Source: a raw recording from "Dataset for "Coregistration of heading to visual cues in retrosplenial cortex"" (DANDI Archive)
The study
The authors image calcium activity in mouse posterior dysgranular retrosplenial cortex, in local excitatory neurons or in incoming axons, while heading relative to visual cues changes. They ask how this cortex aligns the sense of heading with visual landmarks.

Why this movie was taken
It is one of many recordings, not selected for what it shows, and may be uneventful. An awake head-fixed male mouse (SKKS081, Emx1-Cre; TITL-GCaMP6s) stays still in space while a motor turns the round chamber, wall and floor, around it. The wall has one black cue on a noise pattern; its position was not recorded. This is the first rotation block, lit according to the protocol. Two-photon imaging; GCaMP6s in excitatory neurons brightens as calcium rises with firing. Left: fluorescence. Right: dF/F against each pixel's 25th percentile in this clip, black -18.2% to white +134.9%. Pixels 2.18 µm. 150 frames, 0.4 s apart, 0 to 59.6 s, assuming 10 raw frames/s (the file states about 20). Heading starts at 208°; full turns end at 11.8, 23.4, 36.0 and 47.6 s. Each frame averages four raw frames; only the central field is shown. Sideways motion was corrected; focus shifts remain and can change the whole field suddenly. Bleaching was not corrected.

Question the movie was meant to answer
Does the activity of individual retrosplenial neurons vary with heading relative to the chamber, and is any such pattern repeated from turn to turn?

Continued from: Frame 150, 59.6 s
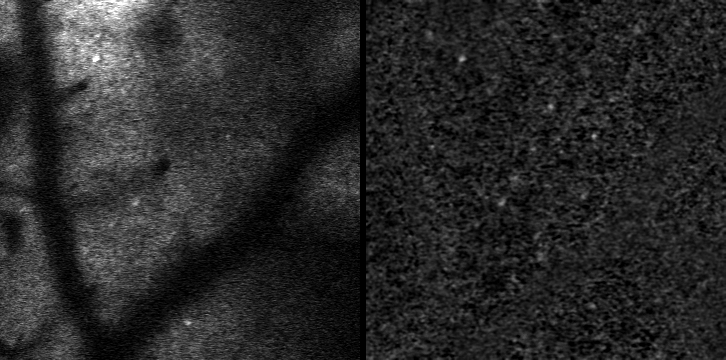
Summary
Excitatory neurons in retrosplenial cortex integrate visual, head-direction and local inputs. When they spike, calcium enters and GCaMP6s brightens, then fades; here signals usually fell to half within about 0.8 s after a plateau. With the head fixed and the chamber turning, visual input probably dominates, although arousal and movement can also drive cells.

Activity stayed sparse and changed hands constantly: small sets of neurons fired, faded and were replaced by neighbours. Wider recruitment appeared near mid-turn, at 5.6 to 6.4, 17.6 to 18.4, 29.6 and 54.0 to 54.4 s, and only modestly at 42.4 s. It also appeared early in the fourth turn, at 36.4 and 38.0 s, when the neuropil rose almost as high as in the first burst. Lulls followed at 8.8 and 19.2 to 20.0 s, and activity was faint at 28.8, 40.8 and 50.4 s. One neuron between the vessels fired for seconds near the end of each of the first four turns with changing partners, but not on the fifth. The network was quiet at 59.6 s. Vessels and quiet tissue stayed constant, so focus shifts explain little of this.

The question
Yes for a minority of neurons, no for most. Four small upper sites fire almost only between 150° and 260° past the starting heading. Two of them, one beside the short vessel branch, peak within about 20° of each other on all five turns; the other two are faint on one turn each. The neuron between the vessels fires at roughly 290° to 350° on turns one to four. One across the oblique vessel peaks at 78°, 86° and 85° on turns one, two and four, but is silent on turn three. Across all 189 active sites, repetition between the four full turns is weak (mean correlation 0.11) but greater than when turns are shifted at random against each other. About 6% of sites repeat convincingly, where 1% would by chance. In a second recording of the same field, started at another heading, matched sites again tend to prefer similar headings.

Other cells count against narrow tuning. The headings at 0.0 and 59.6 s nearly match, yet the bright cells differ. One neuron between the vessels is bright at both 15.2 and 31.6 s, about 115° apart. Five turns and unmeasured arousal and movement limit any firm conclusion about single cells.

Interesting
1. The upper sites recur every 11 to 13 s, following the uneven turn durations. The total number of active cells does not recur at that period, so a heading-linked subset seems to be mixed into activity with other causes. Confidence in the recurrence is high; a visual cause is likely but unproven. Changing rotation speed, reversing direction or holding the chamber still, while tracking pupil and face, would test it.

2. Network-wide surges of neuropil calcium come at mid-turn on turn one but early in turn four. They could reflect arousal or movement. Abnormal synchronous events occur in some GCaMP6 lines, mainly Emx1-Cre with GCaMP6f and rarely with GCaMP6s (PMC5604087); these surges are modest and last a second or more, but the movie cannot exclude a link. Field-potential recording with face tracking would separate them.

3. A cell across the oblique vessel, dim for the first 10 s and often bright later, is low at 29.6 and 54.4 s during bursts but also around 41 s in a lull. It fades gradually and starts before the bursts, so pauses in firing fit better than refocusing. Inhibition is possible, with low confidence. A calcium-independent red marker and silencing local interneurons would test both.

